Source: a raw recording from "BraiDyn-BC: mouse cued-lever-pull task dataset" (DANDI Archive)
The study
25 water-restricted, head-fixed mice were trained over 15 sessions to pull a lever with the right forelimb after a tone for water, during wide-field cortical imaging and behavioural recording. The same mice were also imaged at rest and, under anaesthesia, during sensory stimulation. The collection was made to relate cortex-wide activity to movement and to behavioural change during learning.

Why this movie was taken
It is an awake resting-state recording made after the task on training day 15, with the animal satiated. Male VGluT1-Cre::Ai162 mouse, 129 days old; GCaMP6s in excitatory neurons reports population calcium, not single cells. Dorsal cortex through intact skull; olfactory bulbs top, visual cortex bottom, left hemisphere left. Left panel: blue-excited fluorescence, fixed contrast. Right panel: blue minus violet dF/F against each pixel's 25th percentile in this clip, -4.9% (black) to +26.3% (white); some vessel signal remains. A 59.4 s excerpt, 199 frames about 0.3 s apart, each averaging 9 raw frames, so faster events are blurred. Scale not recorded. No tones or rewards. Lever pulls: 3.3, 6.0-6.5, 16.3-17.5, 35.0-37.4, 49.7, 53.3-54.8 s; licks 16.8-17.0 s. Load-sensor movement (2 s means) is highest at 16-18, 34-38 and 54-56 s.

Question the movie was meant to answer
How does activity across the dorsal cortex vary at rest, and does it relate to spontaneous lever pulls and body movement?

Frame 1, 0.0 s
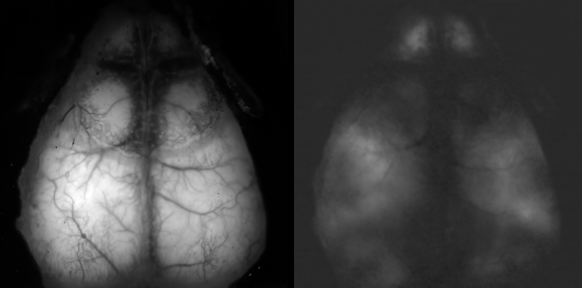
The dorsal cortex of an awake, satiated mouse is idling without tones or rewards, yet its excitatory neurons are already active in patches. Motor areas lie toward the front, somatosensory areas laterally behind them, retrosplenial cortex along the midline and visual cortex at the back, with the olfactory bulbs ahead of the cortex. Thalamic input and connections within and between the hemispheres normally make these areas rise and fall together, while arousal and movement shift the whole network. When VGluT1 neurons fire, calcium enters and GCaMP6s brightens; its decay over roughly a second means each map also carries recent activity. The light pools many cell bodies, dendrites and axons, so it shows populations rather than single neurons.

The recording asks how this spontaneous activity varies, and whether it follows lever pulls and body movement. Now, 3.3 s before the first pull, both olfactory bulbs are raised, perhaps through sniffing-related input. Lateral, probably somatosensory, cortex is moderately active on both sides, strongest anterolaterally on the left and posterolaterally on the right, so the hemispheres are only partly matched. Frontal and midline cortex, including retrosplenial, sits near its low baseline, and visual cortex is only weakly raised. This is a regional pattern, not a cortex-wide surge.

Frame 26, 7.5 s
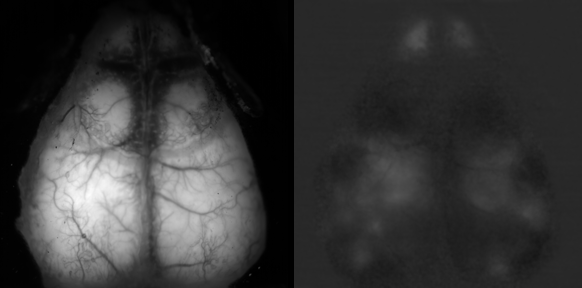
The sensorimotor cortex switches between quiet and broad bilateral activity, and both broad episodes here coincide with lever pulls. The opening activity collapses by 1.2 s, leaving mainly a right posterior patch. Left lateral cortex and small posterolateral patches on both sides are already active at 2.4 s, before the first pull. Lateral, probably somatosensory, cortex then rises in both hemispheres at 3.6 s, more strongly on the left, opposite the pulling limb. It quiets by 5.1 s and rises again around the paired pulls at 6.0 and 6.5 s, about as strongly but now more medially and evenly, peaking near 6.6 s.

The bilateral spread suggests that whole-body movement, whisking or arousal adds to forelimb drive and touch or joint feedback. The sharp midline signal at both pulls follows the sagittal sinus, so it probably reflects blood or brain movement rather than retrosplenial firing.

Now, a second after the pull, activity persists in more medial parietal cortex, probably limb and trunk somatosensory areas, while far-lateral and frontal cortex are low. The bulbs are raised again, but they do not consistently track pulling.

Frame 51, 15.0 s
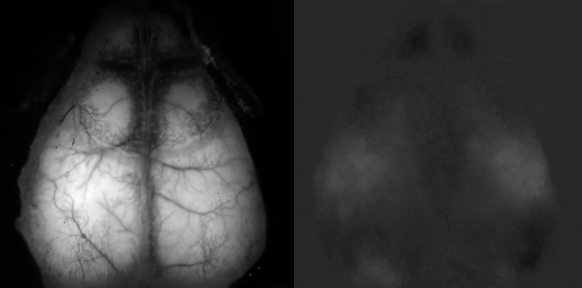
The resting cortex passes through a series of regional patterns without any lever pull, including a broad bilateral one. The post-pull parietal activity fades by 8.7 s, then right lateral somatosensory cortex becomes active at 9.9 s, with a weaker left counterpart. By 10.2-10.8 s most of somatosensory cortex is active on both sides, at about 4-6% above baseline, not far below the level around the 3.3 s pull, while anterolateral frontal cortex stays low. At 11.4 s excitatory populations in both bulbs, paired medial frontal areas and scattered somatosensory and posterior patches are still raised together. Most of this is gone by 12.0-12.6 s, and at 13.8 s frontal motor areas are active on both sides while much of lateral cortex is low.

Now the balance reverses: lateral, probably whisker or face, somatosensory cortex rises bilaterally, frontal activity weakens and the bulbs are below baseline. Callosal connections and shared thalamic or arousal input probably produce this mirrored activity; body movement, moderate at 10-12 s, or unseen whisking could also contribute. The next pull is still 1.3 s away, so preparation is possible but unproven. These pull-free episodes qualify the earlier link: broad bilateral sensorimotor activity does not require a lever pull.

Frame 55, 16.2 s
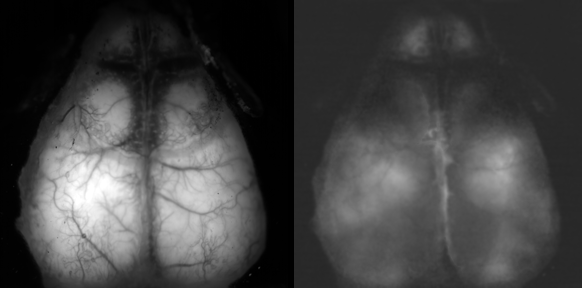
The somatosensory cortex of both hemispheres is recruited about a second before the lever registers a pull at 16.3 s. Between 15.0 and 15.3 s, excitatory activity spreads from the lateral patches into more medial parietal cortex, probably limb and trunk areas. It strengthens until 15.6 s, holds, and lifts a little further at 16.2 s, while posterior, probably visual, cortex is raised more weakly, mainly on the right. The bulbs climb steadily from below baseline, perhaps with renewed sniffing, yet anterolateral frontal cortex stays low.

This order suggests that the mouse was already shifting posture or becoming aroused, with touch and joint feedback driving somatosensory cortex before the lever moved. Preparation could contribute, but the weak frontal signal and the similar strength on both sides do not single out right-forelimb motor planning. The sinus signal flickers at 15.3 s, fades, then returns at 16.2 s, so it is not tied only to lever pulls and probably reflects brain or blood movement during body motion.

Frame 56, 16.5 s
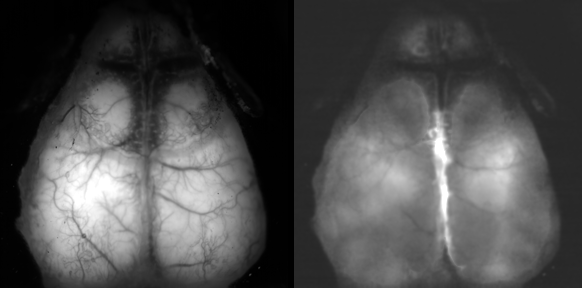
The mouse's cortex shifts from a somatosensory pattern to a more general rise as the pull begins at 16.3 s. Frontal motor cortex, low a moment ago, lifts by about 5% on both sides, and the tissue between the active parietal patches and the visual areas lifts too. The somatosensory patches climb by about as much again, reaching nearly 20% medially, so they remain strongest but stand out less against the raised surroundings. Pull-related motor output, the licks due at 16.8 s and movement-linked arousal could all recruit excitatory neurons this widely. The similar rise in both hemispheres again argues against a purely right-forelimb command.

Not all of this is necessarily firing. The sagittal sinus surges within one frame, surface vessels now stand out as dark lines, and the medial borders of frontal cortex sharpen. Body movement has probably displaced the brain or altered blood volume, which could add to the even frontal rise. The bulbs fall, with vessel-like detail emerging on the left, so the decline cannot be assigned to reduced sniffing alone.

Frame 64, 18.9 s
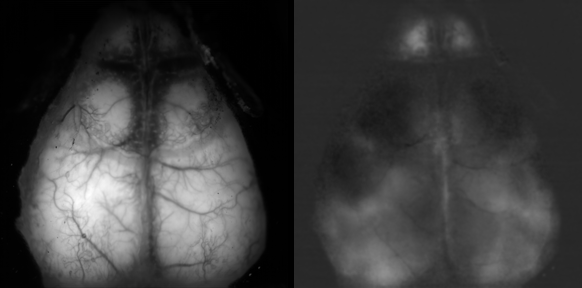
The somatosensory cortex of both hemispheres peaks during the pulling and licking, then the network withdraws from front to back. Medial parietal, probably limb and trunk, populations reach about 20% above baseline at 16.8 s and stay high through 17.7 s, consistent with touch and joint feedback plus slow GCaMP6s decay. Roughly 15% is present before blood correction, so the response is mainly calcium. The sinus signal collapses by 17.4-17.7 s while this activity persists, so the somatosensory response is not simply brain or blood movement.

Activity then shifts to posterolateral bands on both sides, perhaps parietal association or posterior whisker areas, as the medial parietal patches fade from 18.0 s. By 18.9 s, frontal motor cortex and left lateral somatosensory cortex are at or below baseline. Indicator decay alone would not take them below it, so reduced firing is likely; blood absorption in frontal cortex hardly changes then, so it does not explain that loss. A right posterior visual focus becomes as strong as parietal cortex at 17.1 s, then fades as the left focus takes over by 18.9 s. The bulbs dip at 16.8 s, then climb strongly as the cortex quiets, again showing that they do not simply follow pulling.

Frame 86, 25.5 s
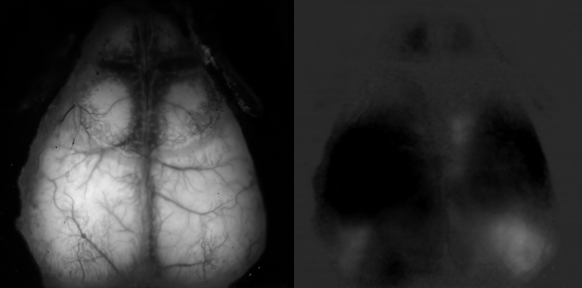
The excitatory network alternates between sensorimotor and visual territories with no lever pull to drive it. Lateral somatosensory cortex sinks well below baseline on both sides by 20.1 s, most deeply on the left, then recovers as visual cortex rises bilaterally at 21.0 s, with the left posterior focus outlasting the right. By 22.5 s lateral somatosensory cortex is raised and posterolateral visual cortex low. Small paired visual patches then appear at 23.7 s, and by 24.0 s both visual territories surge to about 20% above baseline. Lateral somatosensory, retrosplenial and frontal cortex rise more weakly around a low core in each medial parietal area. The surge halves by 24.3 s, so it is probably a brief volley shared through thalamic or callosal connections; its trigger is not recorded.

Frontal-to-parietal sensorimotor populations then collapse between 24.6 and 25.5 s, far more widely on the left, while right lateral visual cortex stays active. Fluorescence before blood correction falls as far, which favours a regional loss of firing. Little body movement preceded it, so fading movement feedback is an unlikely cause. The bulbs swing above and below baseline every two to three seconds, perhaps with sniffing. Large resting swings therefore need no pull.

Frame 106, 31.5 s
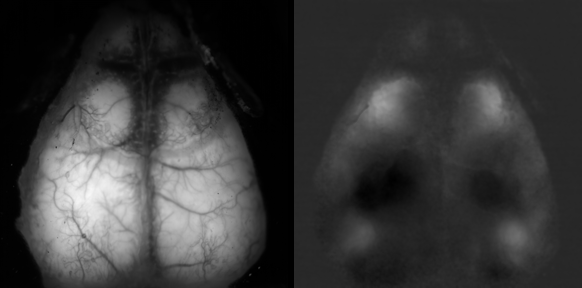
The excitatory network stays split: frontal motor populations become active while parietal somatosensory cortex reads low, again without a pull. Paired anterolateral frontal areas rise by 26.4 s and fade by 27.6 s. They return more strongly at 29.7-30.0 s and remain high now, joined by matched posterolateral patches, probably visual areas. Such symmetry suggests callosal coupling or shared thalamic drive. In other mice this frontal region includes orofacial and premotor cortex, but no licks are logged and the next pull is 3.5 s away, so an unrecorded face movement is only a guess.

Somatosensory cortex recovers briefly at 27.9-28.5 s, including a small left patch, perhaps limb cortex, then falls again by 29.1 s. The sinus brightens with this recovery and body movement is above average at 28-30 s, so a movement without a pull may have driven it. The parietal low zone is now smaller and still deeper on the left, but its fluorescence before blood correction has returned close to baseline. Reduced blood absorption, once subtracted, therefore accounts for much of the apparent depth, and true silence is uncertain. Both bulbs rise at 28.5-29.4 s, just before frontal cortex climbs, and only weakly accompany it afterwards.

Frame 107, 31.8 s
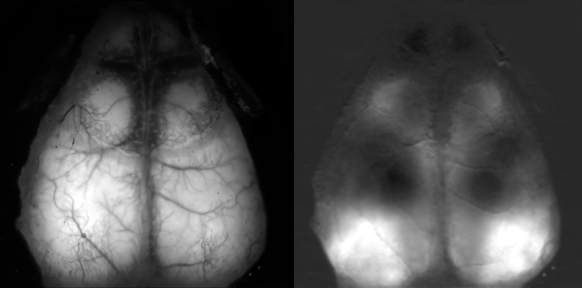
The visual cortex of both hemispheres ignites almost at once. The small posterolateral patches active at 31.5 s give way within 0.3 s to near-ceiling calcium across both visual territories, about 26% above baseline. The same sequence, patches and then a slightly smaller surge, occurred at 24.0 s, so this is a repeated resting event. So fast and matched a rise suggests a synchronous volley of excitatory firing, probably from shared thalamic or arousal input, with callosal fibres helping to align the two sides. An eye movement, a blink or a change in what the mouse sees could trigger it, but none is recorded.

Retrosplenial cortex rises more moderately on both sides of the dark sinus, consistent with its known visual connections. Paired frontal activity weakens, while somatosensory cortex keeps a low core on each side, so this is a posterior surge rather than a cortex-wide one. The bulbs drop below baseline.

Newly sharp vessel edges mark a minute image shift, which is far too small to produce broad visual activation; body movement is low. The next pull is 3.2 s away, so this surge does not accompany one.

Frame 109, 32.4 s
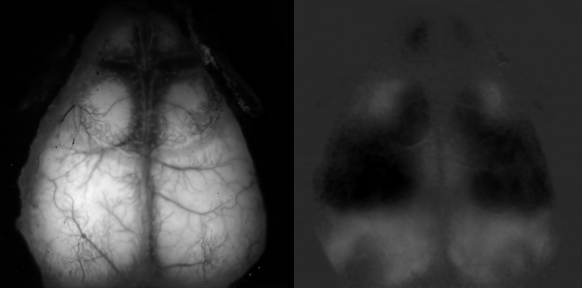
The excitatory network drops into widespread quiet, with the visual surge proving very brief. Visual cortex loses half its signal within 0.3 s on both sides and is only weakly raised by 32.4 s. Its posterolateral core, probably within primary visual cortex, falls furthest, most clearly on the left, while surrounding areas outlast it.

Somatosensory suppression, until now confined to a core on each side, spreads sharply at 32.4 s across lateral cortex and into medial frontal motor areas. Anterolateral frontal patches persist through 32.1 s and then weaken, while retrosplenial cortex settles near baseline. The low zone stops abruptly at the visual border, and its spread also appears before blood correction, favouring a regional loss of firing, perhaps from reduced thalamic drive. The depth of the medial parietal core is less certain, because subtracting a fall in blood absorption makes much of it. A loss of excitatory drive soon after a visual surge also followed the 24.0 s event.

The visual fall, from about 26% to 13% and then 3-4% in successive frames, leaves little room for slow indicator decay, so firing probably stopped almost at once. Blood absorption in visual cortex hardly changes meanwhile. The next pull remains 2.6 s away.

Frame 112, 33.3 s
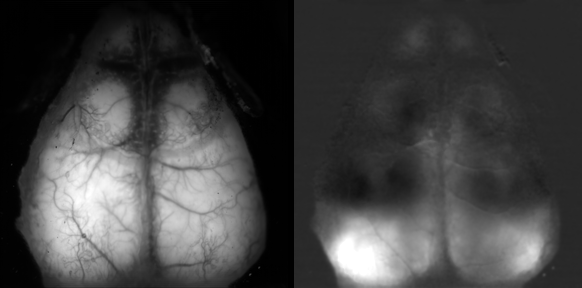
The visual cortex fires another bilateral surge about 1.5 s after the last, following the same sequence. Excitatory activity first reaches a trough at 32.7 s, when somatosensory suppression is deepest and the posterior visual core falls to baseline or below. Paired posterolateral patches, probably within visual cortex, then rise at 33.0 s, and calcium spreads through both visual territories by 33.3 s, reaching the display ceiling on the left and staying more lateral on the right.

Fluorescence before blood correction also jumps, by about 14% on the left, so most of the surge reflects firing rather than a vascular signal. Repetition suggests rebound from shared thalamocortical quiet or a recurring visual or eye-movement input, neither recorded.

Somatosensory cortex recovers partway, leaving separate low pockets on the left, while anterolateral frontal patches fade. The bulbs rise now but fell during the surges at 24.0 and 31.8 s, so they are not reliably coupled to them. The next pull is 1.7 s away; rising arousal before movement is possible but unproven.

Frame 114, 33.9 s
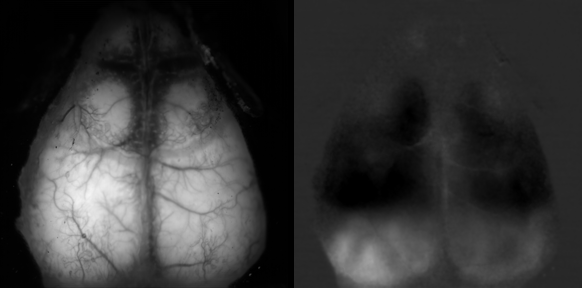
The excitatory network repeats its surge-then-quiet cycle: visual firing ebbs first, then sensorimotor populations fall silent together. Visual calcium drops steeply by 33.6 s on both sides, while somatosensory cortex barely changes. By 33.9 s suppression deepens across lateral somatosensory cortex and into medial frontal motor areas, with a distinct pocket on the left. Sensorimotor quiet also spread about 0.6 s after the 31.8 s surge and a little over a second after the 24.0 s one. Visual volleys may therefore repeatedly lead into sensorimotor quiet through shared thalamocortical or arousal dynamics, though three episodes are little evidence.

Unlike last time, the left visual core keeps elongated active patches while the right settles to a weak, even level. The sinus now stands above the darkened tissue beside it, and fluorescence before blood correction falls in somatosensory cortex as well, favouring reduced firing. The bulbs rise briefly at 33.6 s, then fade. The next pull, 1.1 s away, is preceded here by sensorimotor quiet rather than build-up.

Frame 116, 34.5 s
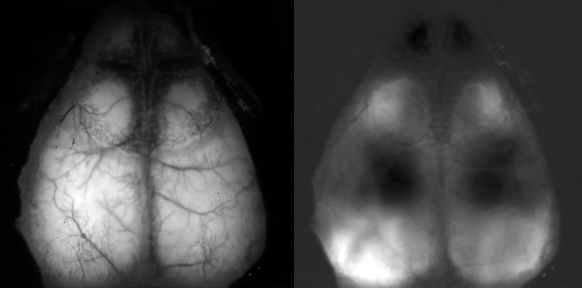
The visual cortex fires yet another bilateral surge, and anterolateral frontal cortex joins it half a second before the lever registers a pull at 35.0 s. The surge is present by 34.2 s, strongest on the left. It comes only about 0.9 s after the previous one, against 1.5 s before that, so these volleys are not regularly spaced. It largely persists at 34.5 s, while anterolateral frontal populations rise on both sides from near baseline to about 12% within 0.3 s and lateral somatosensory cortex recovers. Frontal fluorescence before blood correction rises just as far, so this is probably firing.

A low core remains in each medial parietal cortex, probably in the limb and trunk areas that were active before the 16.3 s pull. Limb feedback is therefore unlikely to drive this change. Rising arousal, facial movement or motor preparation could, and load-sensor movement is high from about this time, but the frontal symmetry does not single out the right forelimb. Both bulbs sink well below baseline, opposite to frontal cortex.

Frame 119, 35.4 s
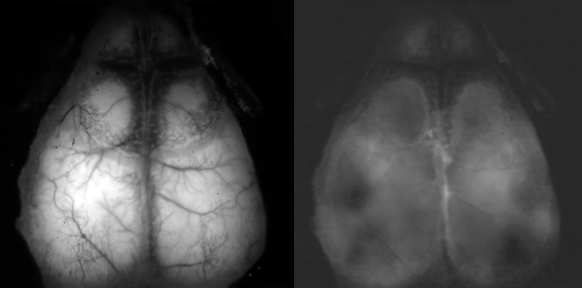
The somatosensory cortex escapes its suppression as the mouse pulls at 35.0 s, replacing the opposition between visual and sensorimotor areas with a more even bilateral state. At 34.8 s, just before the pull, frontal and visual calcium is already falling, while somatosensory suppression persists and extends laterally. By 35.1 s the medial parietal low cores have largely filled, and by 35.4 s activity strengthens in an anterolateral somatosensory patch on the left, perhaps forelimb cortex, and more broadly in right parietal cortex.

This order favours movement feedback and arousal driving the recovery, as limb and trunk areas do not build up before this pull as they did before the 16.3 s one. Lateral somatosensory and posterolateral visual pockets stay low, so recruitment is selective. The sinus surges by 35.1 s and then fades while parietal activity grows; brain or blood movement probably contributes to the initial even lift, less to the later rise. The bulbs recover above baseline.

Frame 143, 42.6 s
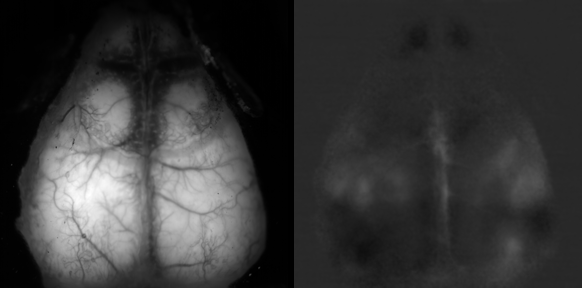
The somatosensory cortex of both hemispheres peaks early in the bout of pulls, stays active through it, then gives way to weaker, more lateral patterns. Medial parietal, probably limb and trunk, populations reach nearly 19% above baseline at 36.0 s, within a second or so of the first pull. They are still at about 12% at 37.8 s, just after the last pull at 37.4 s, while anterolateral frontal cortex stays low. As at 16.3 s, this fits touch and joint feedback from body movement better than a right-forelimb motor command.

By 39.0 s the response has collapsed as load-sensor movement wanes. Frontal cortex rises modestly on both sides from 39.3 s and peaks near 40.5 s. Lateral, probably whisker or face, cortex is active bilaterally at 41.4 s without a pull, and has now weakened, alongside a small right visual patch.

The bulbs climb through the bout, peak at 37.8 s and are now below baseline; a sniffing bout with movement is plausible, so my earlier separation of bulbs from pulling was too firm. The sinus signal fades only gradually, suggesting slow blood-volume recovery.

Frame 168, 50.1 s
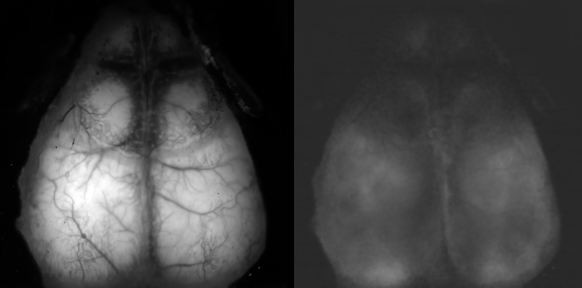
The somatosensory cortex of both hemispheres is recruited again around the brief pull at 49.7 s, ending several seconds in which visual activity became lopsided. The right visual patch strengthens alone by 43.8 s and fades by 45.0 s, then both visual territories are active at 46.2 s. By 47.7 s the right side has largely dropped out while the left posterior focus intensifies, and by 48.9 s right lateral visual cortex is below baseline. Shared arousal cannot alone explain this split; unequal input from the two eyes or local cortical dynamics are guesses.

At 48.9 s anterolateral cortex is raised, more on the left, but medial frontal motor areas are low. Now parietal, probably limb and trunk, populations are moderately raised on both sides, with weaker visual activity, consistent with movement feedback plus arousal. The sinus signal, nearly gone at 48.9 s, returns, so blood or brain movement probably contributes. The bulbs peak at 45.0-46.2 s without a pull and are only weakly raised now, weakening the link to pulling I proposed last time.

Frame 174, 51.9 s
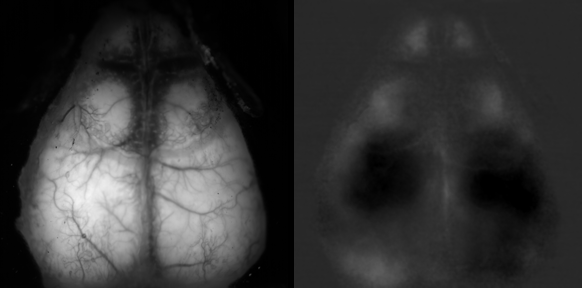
The somatosensory cortex swings from moderate activity to bilateral suppression after the brief pull, and frontal cortex then rebounds. Parietal calcium has mostly fallen by 50.7 s as medial frontal areas go low. The low zone then moves back from frontal and anterolateral cortex into parietal, probably limb and trunk, areas, and deepens through 51.9 s. The 16.3 s pull was also followed by a front-to-back withdrawal, so this may be a recurring post-movement sequence as feedback and arousal wane.

Frontal cortex recovers by 51.6 s, and paired anterolateral patches are now active, restoring the frontal-parietal opposition seen at 31.5 s without a pull. Opposite changes in neighbouring areas favour altered firing. Parietal fluorescence falls to about 3% below baseline before blood correction, and subtracting a fall in blood absorption supplies the rest of the trough, so its full depth is uncertain.

The left visual focus outlasts the right by over a second and is only now weakening, extending the earlier lopsidedness. The bulbs rise by 50.4 s and stay high as parietal cortex quiets. The next pull is 1.4 s away, so preparation remains a guess.

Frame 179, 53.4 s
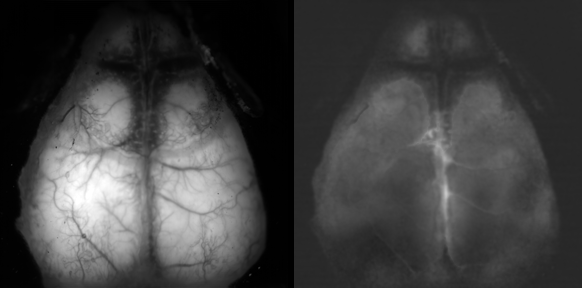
The somatosensory cortex climbs out of suppression over about a second before the lever registers a pull at 53.3 s, then a sudden, even rise accompanies the pull. Anterolateral frontal populations strengthen on both sides by 52.2 s, with activity extending along lateral cortex, while the left visual focus fades. From 52.5 s the parietal low zones shrink backward and become shallower, while frontal activity dips only slightly. The refilling also appears before blood correction, suggesting returning excitatory drive, perhaps from rising arousal or early movement. Tissue flanking the sinus is modestly raised from 52.2 s, so some retrosplenial firing is plausible.

By 53.4 s the sinus and its tributaries surge within one frame and frontal borders sharpen, so brain or blood movement probably inflates the even lift; left posterior visual cortex stays low. Frontal activity leads this pull by over a second and also rose half a second before the 35.0 s pull. However, it was absent before the 16.3 s pull and equally paired at 30.0-31.5 s without one, so it could be preparation or a shared arousal state. Parietal states before pulls have now differed three ways: raised at 16.3 s, suppressed at 35.0 s, recovering here.

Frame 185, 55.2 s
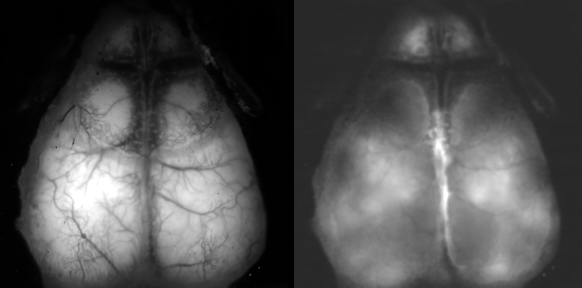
The somatosensory cortex of both hemispheres builds strong activity through the 53.3-54.8 s bout of pulls, as it did during the other two bouts. Medial parietal, probably limb and trunk, populations rise by 53.7 s and keep strengthening past the last pull, to nearly 20% above baseline, fitting touch and joint feedback from the high load-sensor movement now under way. About 14% is present before blood correction, so most of the response is calcium. Slow GCaMP6s decay helps hold the level, but further growth at 55.2 s implies continued firing. A lateral pocket, perhaps whisker or face cortex, stays comparatively low, more lastingly on the left, so recruitment is selective.

Visual cortex joins only from 54.3 s, in paired posterior patches, suggesting arousal or visual input arriving after the somatosensory response. Anterolateral frontal cortex meanwhile sinks to a low level, again unlike a sustained right-forelimb motor command. These opposite changes cannot be one uniform movement or blood-volume effect, although the sinus surge at 55.2 s may inflate the latest broad rise.

The bulbs climb steadily, strengthening their proposed link to prolonged movement, perhaps through sniffing.

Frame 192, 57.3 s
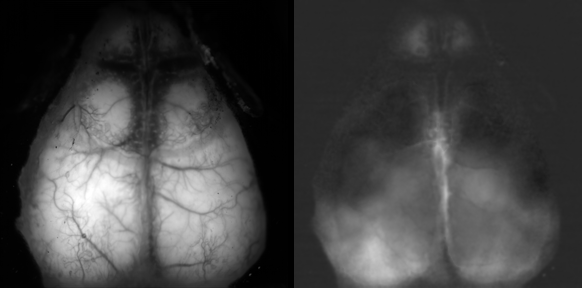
The sensorimotor cortex withdraws from front to back after the 53.3-54.8 s pull, as it did after the 16.3 s pull. Parietal, probably limb and trunk, populations peak near 55.5 s, while body movement is still strong, and hold fairly high through 56.7 s. The sinus signal dips by 55.8 s while parietal activity remains, so blood or brain movement does not explain most of this response. Activity meanwhile strengthens in paired posterolateral bands, perhaps parietal association or trunk areas.

From 57.0 s parietal calcium falls quickly, and by 57.3 s frontal and lateral somatosensory cortex are low on both sides. Waning feedback and arousal probably reduce firing, though delayed blood volume could deepen the loss.

Visual emphasis moves from a right posterior patch at 55.5 s to a left focus that outlasts the parietal response, again resembling the 16.3 s sequence. The bulbs now fade with sensorimotor cortex, whereas they climbed as it quieted after that earlier pull, so their timing still varies.

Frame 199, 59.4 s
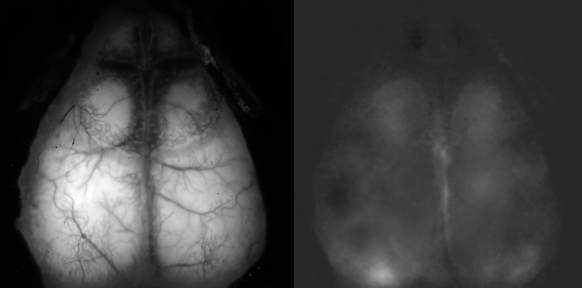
The sensorimotor network settles into a weaker, patchy resting state, with frontal motor cortex recovering before lateral somatosensory cortex. At 57.6 s anterior frontal areas begin to lift as a low band deepens behind them on both sides. Paired frontal areas are modestly active from 57.9 s, and the low band shrinks to lateral pockets by 58.2 s. The brief 49.7 s pull also ended in backward-moving suppression and frontal rebound, so fading movement feedback and shifting thalamocortical drive may produce a recurring sequence. Left lateral suppression returns at 59.1 s while the right is milder.

Visual activity drains from both hemispheres, leaving a small left focus near the posterior border, so local input or circuit dynamics probably sustain it. The sinus fades slowly, consistent with blood-volume recovery. The bulbs dip, rebound by 57.9 s and end below baseline, so my last note linked their fading too closely to sensorimotor cortex.

Across this clip, bouts of pulling accompany broad parietal activity, but large resting swings also occur without pulls.

